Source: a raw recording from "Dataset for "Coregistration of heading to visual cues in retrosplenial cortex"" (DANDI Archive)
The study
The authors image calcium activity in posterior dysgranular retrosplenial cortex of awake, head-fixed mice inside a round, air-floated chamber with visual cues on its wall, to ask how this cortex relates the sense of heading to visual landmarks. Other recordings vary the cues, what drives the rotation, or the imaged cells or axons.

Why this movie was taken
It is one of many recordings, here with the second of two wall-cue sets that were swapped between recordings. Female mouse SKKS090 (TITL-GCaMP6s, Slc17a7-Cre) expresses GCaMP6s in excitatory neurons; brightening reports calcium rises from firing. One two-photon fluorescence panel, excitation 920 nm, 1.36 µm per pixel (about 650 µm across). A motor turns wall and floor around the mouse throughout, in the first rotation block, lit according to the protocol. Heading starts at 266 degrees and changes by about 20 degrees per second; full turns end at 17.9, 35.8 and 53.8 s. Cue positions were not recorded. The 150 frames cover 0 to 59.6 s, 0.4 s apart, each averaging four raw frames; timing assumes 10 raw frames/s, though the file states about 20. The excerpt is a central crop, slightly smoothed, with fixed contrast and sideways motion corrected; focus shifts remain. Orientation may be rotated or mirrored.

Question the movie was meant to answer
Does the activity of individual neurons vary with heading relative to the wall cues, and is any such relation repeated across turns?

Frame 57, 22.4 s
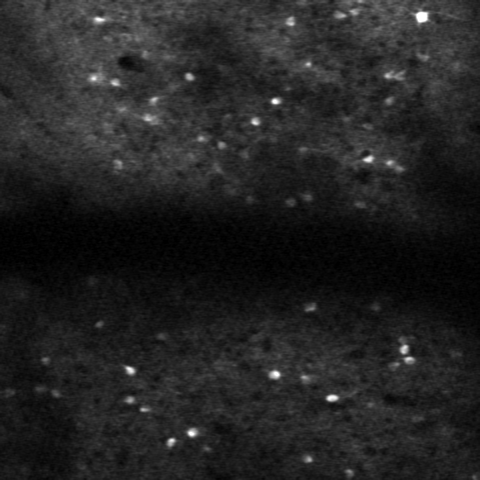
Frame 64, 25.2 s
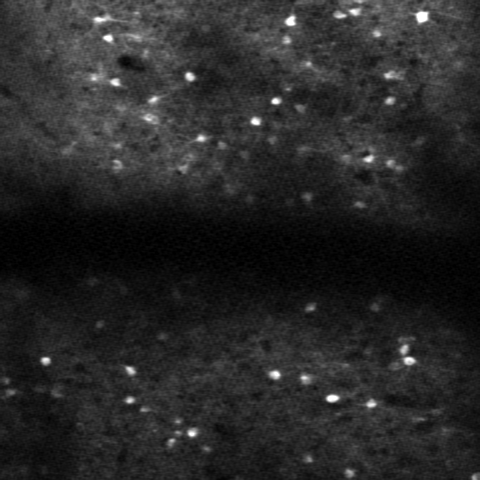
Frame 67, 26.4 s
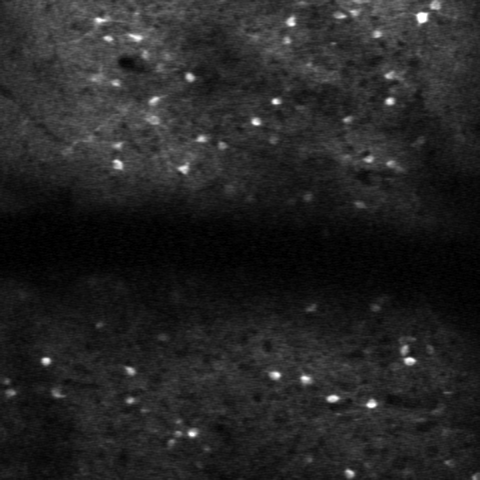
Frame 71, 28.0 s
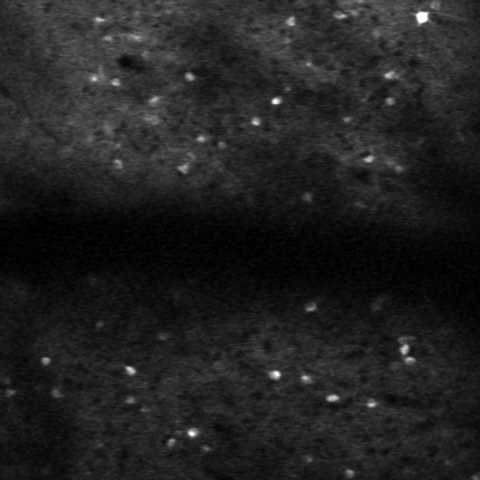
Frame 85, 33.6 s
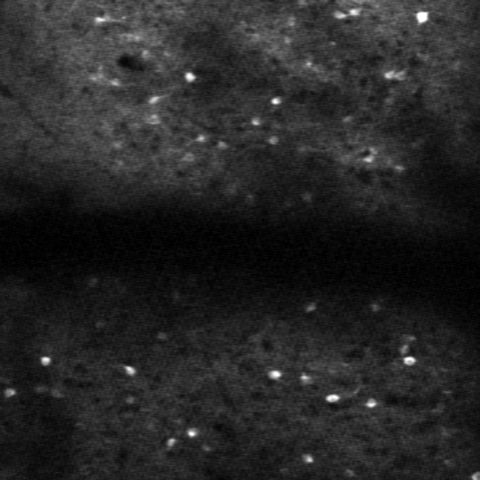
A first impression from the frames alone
Several candidate cells share one heading range (about 10 to 20 degrees) instead of spreading around the circle. Seen: near 23-24 s and 41 s several different somata brighten at nearly the same point of the turn. At 59.6 s three of them are up again, strongly or weakly: the far soma, the soma with processes, and the compact soma between vessel and band. With a 17.9 s turn these times fall within about 20 degrees of each other. The notes judged cells one at a time and did not consider that the best candidates share a phase. Known: a head-direction code would be expected to spread preferred headings, whereas a response to a salient view, or a startle or movement it triggers, would pile up at one heading. Inference: one cue or seam in the wall may drive a small group, or trigger a body movement that moves the plane and recruits cells. The plane was moving at 23, 41 and 59.6 s, and in the first turn (near 5.4 s) the shared gain was weak, so depth remains a serious rival.

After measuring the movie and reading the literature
Shared direction or shared bursts: still undecided
Nine of 104 active cells brightened at the same point of three successive turns, but six of them also joined bursts at other directions, so in this one-minute clip a group preferring one direction cannot be separated from bursts of activity that happened to fall one turn apart.

The tests this claim most needs cannot be run here: later rotation blocks, cue positions, body and pupil video, a calcium-insensitive channel. The tests that could be run disagree.

The brightenings are real. After heading 5° the far soma rises by 25, 97, 147 and 113 grey levels on turns 1-4, the soma beside the vessel by 34, 150, 57 and 23, the compact soma by 24, 53, 93 and 67. Time courses are calcium-like, and the interference frames fall elsewhere.

Activity comes in eleven bursts at scattered headings; three fall at 15, 16 and 18° on turns 2-4. These involve 26-40 of 104 active cells, no more than the others (18-41). Shuffled burst intervals give such a trio in 8% of cases, and turn 1 has no burst.

Nine of 104 cells rise at all three. Six also join 2-6 other bursts, including the far and compact somata. Three join none: the vessel soma and two objects beyond the dark band that the reader did not name. Against other burst trios, this selectivity ranks in the top 2-5%. On turn 1, not used to choose them, two of the three rise near 5 s, but both have slightly larger rises elsewhere in that turn. One looks like a thin process; near the third a different structure lights up on the last frame; and the vessel soma's last event is partly a neighbour. Clustering of reliable cells gives p from 0.025 to 0.32 over six variants. The same test finds clusters in 2 of 2 movies from other mice and 0 of 2 from this mouse, in other fields.

Bursts go with background-texture change in all five rotation movies and with the chamber still in a sixth, which suggests movement or arousal with plane shift. This cause is inferred, and the texture may contain neuropil activity.

Could processing have made this? Averaging four frames blurs onsets to 0.4 s and cannot place them one turn apart. Only sideways motion was corrected, so depth changes alter gains and reveal neighbours. The excerpt holds only 3.3 turns and ends during the last event, which is the main limit.

I favour burst coincidence for most cells, with possibly 2-3 ordinary heading- or view-related objects. The source paper already reports tiling with a moderate overrepresentation when the cue is in front; landmark and locomotion signals there are known.

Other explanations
1. A salient wall view or heading signal drives a small group (about 30%). For: 3 of 104 objects selective on turns 2-4 and 2 of these also rising on turn 1; the paper's overrepresentation with the cue in front. Against: clustering p 0.025-0.32 across six variants, no turn-1 burst, cue positions unknown, 0 of 2 other movies of this mouse.
2. The view triggers movement that recruits cells and shifts the plane (about 10%). For: background change at 41.2 and 59.2 s. Against: similar change at 14.8, 49.2 and 52.4 s, at other headings. Not testable without body video.
3. Focus change alone (about 5% for the whole effect). For: a neighbour appears beside #49 at 59.6 s, other structures near #294. Against: fast rise with slow decay in round somata; somata change little with a few microns of axial motion (PMC7318612). No calcium-insensitive channel, so not fully excluded.
4. Interference-pattern frames: rejected; they fall near 3, 8, 14, 21, 29, 39 and 51 s.

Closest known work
PMC10082791 (opened, in part) is nearest: same data and question; it reports tiling plus a moderate pile-up with the cue in front, pooled over recordings with known cues and many trials. Left as new: only the co-occurrence with bursts in this recording, which is not established as heading-driven.
PMC7064342 (opened, passages): landmarks anchor most task-active retrosplenial neurons in a head-fixed virtual corridor, weaker when the scene is decoupled from behaviour; differs as a linear task.
PMC7438634 (opened, passages): retrosplenial neurons carry stimulus position and strong locomotion modulation, so visual and movement accounts are both ordinary; gratings, not rotation.
PMC7318612 (opened, passages): running-related axial shifts distort two-photon signals, less so somata; synapses.
PMC6124005 (abstract only): head-direction cells in rat retrosplenial cortex with landmarks.

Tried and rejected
My first conclusion, that only #49 is selective, covered a hand-picked list; the count over all 104 cells found three. My wording "field-wide" was too wide: bursts involve 18-41 of 104 cells. An early result of 6 reliable cells, all within 60°, is at the chance rate (6/104), and such clustering is expected when synchronous cells are shifted together. Per-cell turn correlation: p=0.23 (dF), 0.65 (onset); the same code finds tuning in rec_16005627 (p=0.002-0.005). Period scan: 9-13 cells at other phases for periods 17.2-19.2 s, 7-8 at the shared heading, 2-3 after background regression. A rise above 5 noise units on every available turn: none in the 15° window, three cells in the 30° window. Not possible here: later blocks, cue alignment, body or pupil video, calcium-insensitive channel.

